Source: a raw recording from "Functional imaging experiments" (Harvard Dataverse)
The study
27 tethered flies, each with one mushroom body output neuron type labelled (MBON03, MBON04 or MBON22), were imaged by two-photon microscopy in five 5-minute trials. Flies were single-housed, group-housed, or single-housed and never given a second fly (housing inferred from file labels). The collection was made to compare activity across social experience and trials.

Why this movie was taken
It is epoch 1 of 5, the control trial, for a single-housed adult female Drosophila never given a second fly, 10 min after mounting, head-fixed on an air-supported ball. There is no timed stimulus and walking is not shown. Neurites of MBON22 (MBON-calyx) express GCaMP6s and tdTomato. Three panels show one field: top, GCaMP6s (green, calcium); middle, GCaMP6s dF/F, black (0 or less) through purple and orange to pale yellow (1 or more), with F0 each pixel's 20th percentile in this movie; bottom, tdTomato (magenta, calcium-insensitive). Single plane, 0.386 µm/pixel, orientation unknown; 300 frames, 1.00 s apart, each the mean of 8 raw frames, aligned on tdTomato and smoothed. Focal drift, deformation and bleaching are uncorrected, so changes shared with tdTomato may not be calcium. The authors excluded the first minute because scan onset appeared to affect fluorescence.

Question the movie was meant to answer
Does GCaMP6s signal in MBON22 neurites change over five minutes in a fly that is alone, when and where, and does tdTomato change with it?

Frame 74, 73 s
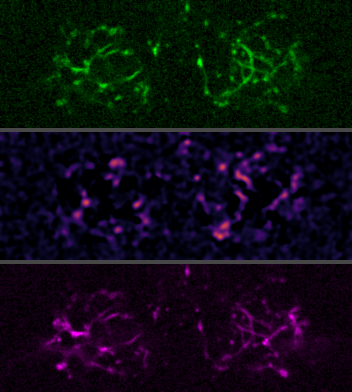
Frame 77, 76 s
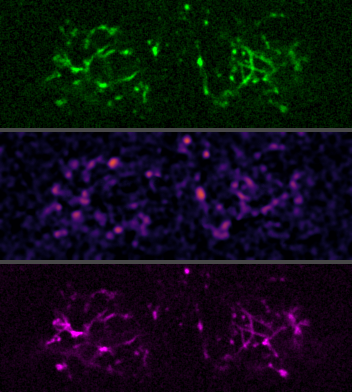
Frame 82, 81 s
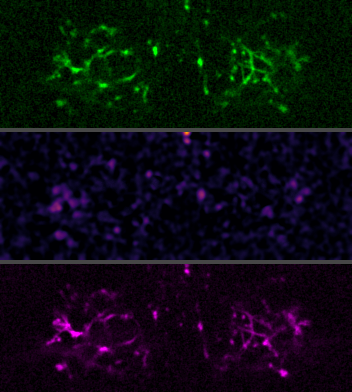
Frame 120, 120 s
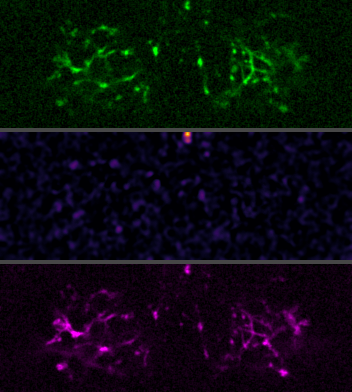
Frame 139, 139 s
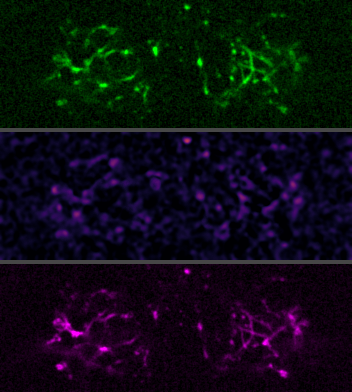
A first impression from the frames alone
Each arbor holds two neurite sets that match across the midline but are nearly independent of each other. The notes give an inner-outer correlation of only about 0.1-0.2, although each set is matched left to right. The sheets agree: at 163 s the neighbouring web has a diffuse dF/F rise with little at its edge; at 194 s the edges and lowest outer punctum are raised while the web is only patchy. A label for one MBON type per hemisphere would be expected to give one dominant signal per arbor. Independent sets imply electrically or chemically isolated compartments of one neuron, or more than one labelled cell. Part of the inner variance is depth noise, which would itself lower the correlation, so the independence could be overstated.

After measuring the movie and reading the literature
Two independent nerve signals behind one fly label
In one fly labelled to show a single type of brain output neuron, the glowing branches on each side form two sets with different green-to-red balance and nearly unrelated activity, each matching its partner across the midline; the simplest, untested, explanation is that two kinds of neuron are labelled.

The label was meant to show one neuron type, MBON22. The test that would settle what follows, single-cell labelling with the same driver, cannot be run here, the driver is unknown, and there is one fly.

What is seen is firm within that fly. The arbors hold two sets of processes with different green-to-red balance, 3.6- to 6.2-fold apart in all five trials. Sorting regions by average colour and only then looking at activity, 9 of 9 outer and 25 of 25 inner regions followed their own set on the opposite side of the brain in this movie, and 45 of 45 and 124 of 125 over five trials. Opposite sides matched (outer 0.87, inner 0.69) but the sets did not (0.08), and removing tdTomato components left this unchanged. Depth noise did not create the independence. Single-plane imaging and averaging of eight raw frames can blend overlapping processes, which would blur the sets together, and smoothing cannot carry signal across the midline. Slow or lagged coupling is not excluded: lagged correlations reached 0.50 in one trial and 0.32 in another, with opposite signs of lag.

What causes it is inferred. Two labelled cell types explain the colour step, and intermediate regions carry outer activity as mixing predicts (r=0.96). But the same rule fits inner activity poorly (r=0.65, shortfall 0.13), and a three-class model of the colours beat two classes, so a third source or incomplete separation is possible. I give two labelled cell types about 70%. Left and right MBON22 with unequal expression get 12%; the mirror symmetry of the colour map (0.85, against -0.38 to -0.53 without mirroring) counts against it. Compartments of one neuron get 10%: they would need a permanent colour step, equal on both sides, that activity never closes. Lateral colour vignetting may inflate the step (rho=-0.72 with distance from midline) but cannot give different time courses. Which set is MBON22 is unknown.

The match across the midline is ordinary: MBON22 has one cell per hemisphere with terminals on both sides, and here agreement is equal within and across the midline.

The record does not mention two sets; the source paper was not found. Extra and uneven expression in split-GAL4 lines is known, so this is a new case of a known kind. If it holds in other flies, a mask over the whole arbor would average two nearly unrelated signals.

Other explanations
(a) One neuron with two isolated compartments, about 10%. For: independence and the poor inner mixing fit. Against: needs a permanent, uniform G/R step in both hemispheres that outer calcium rises never close. A calibre or membrane effect on G/R is not supported: calibre vs static ratio rho=-0.23, p=0.11 overall and -0.25, p=0.22 within inner, though resolution is limited. MBON-alpha3 is modelled as electrotonically compact, but is another cell. Not testable here: continuity of one neurite across the colour boundary in depth.
(b) Left and right MBON22, each bilateral, with unequal expression, about 12%. For: one cell per hemisphere, bilateral terminals. Against: the colour map is mirror-symmetric (r=0.85 at the midline; -0.38 to -0.53 if shifted without mirroring), and mirror-twin cells should not each take one zone on both sides (inference).
(c) Focus, depth, bleaching, background, about 3%. tdTomato does move, strongly in epochs 2 and 4 (inner-left vs outer-left r 0.96, 0.95), but regressing five tdTomato PCs changes nothing. Background green vs sets at most 0.19 in size.
(d) Lateral colour vignetting, about 2%. For: static ratio vs distance from midline rho=-0.72, and mirror symmetry would follow. Against: within inner ROIs the dependence is weak (-0.27, p=0.19; n=25), outer-type nodes sit inside the web, and it cannot create different dynamics. It might inflate the colour step.
(e) Lagged coupling: epoch 3 r=0.50 with outer leading 8 s; epoch 2 r=0.32 with inner leading 4 s; the other three at most 0.18 in size. Inconsistent sign, not excluded.
(f) Three or more sources or something else, about 3%.

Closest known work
Nearest: PMC4273437 (Aso et al. 2014, passages opened). Same: MBON-calyx/MB-CP1 is one cell per hemisphere with bilateral crepine terminals, which explains the left-right match; drivers MB622B and MB242A; split-GAL4 lines can show reporter-dependent extra cells. Differs: anatomy only; no statement found of a second cell with MBON22. Left as new: two nearly independent signals in one nominal MBON22 recording, separable by static G/R.
PMC4273436 (passages opened): warns of off-target and unequal expression between cell types within a driver; no imaging of this cell.
PMC7909955 (passages opened): lists MBON22; no function or label purity.
PMC10069864 (passages opened): MBON-alpha3 modelled as compact; another cell.
PMC7541083 (abstract only): local activity within APL, precedent for compartments; another cell.
PMC10225628 (abstract only): larval calyx output neurons; another stage.
PMC10945696 (searched inside, no match for MBON22, MBON-calyx or its drivers).

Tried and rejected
First ROI pass dominated by dim ROIs, dropped. Depth artefact: rejected. Poor reliability: rejected except epoch 4 inner. Shared background: rejected. Strict inner/outer geometry: rejected. Calibre explaining G/R: not supported. Neighbour leakage from smoothing: rejected by opposite-side matching. Consistent lag: not found. PC1/PC2 split did not repeat cleanly: in epochs 2-5 static ratio loads on PC1 (0.86-0.95 in size), and on PC2 with only 0.33 in epoch 4, because the outer signal dominates; set-based tests were used instead. Field as calyces: unlikely, arbor centres are about 62 um apart (inference).

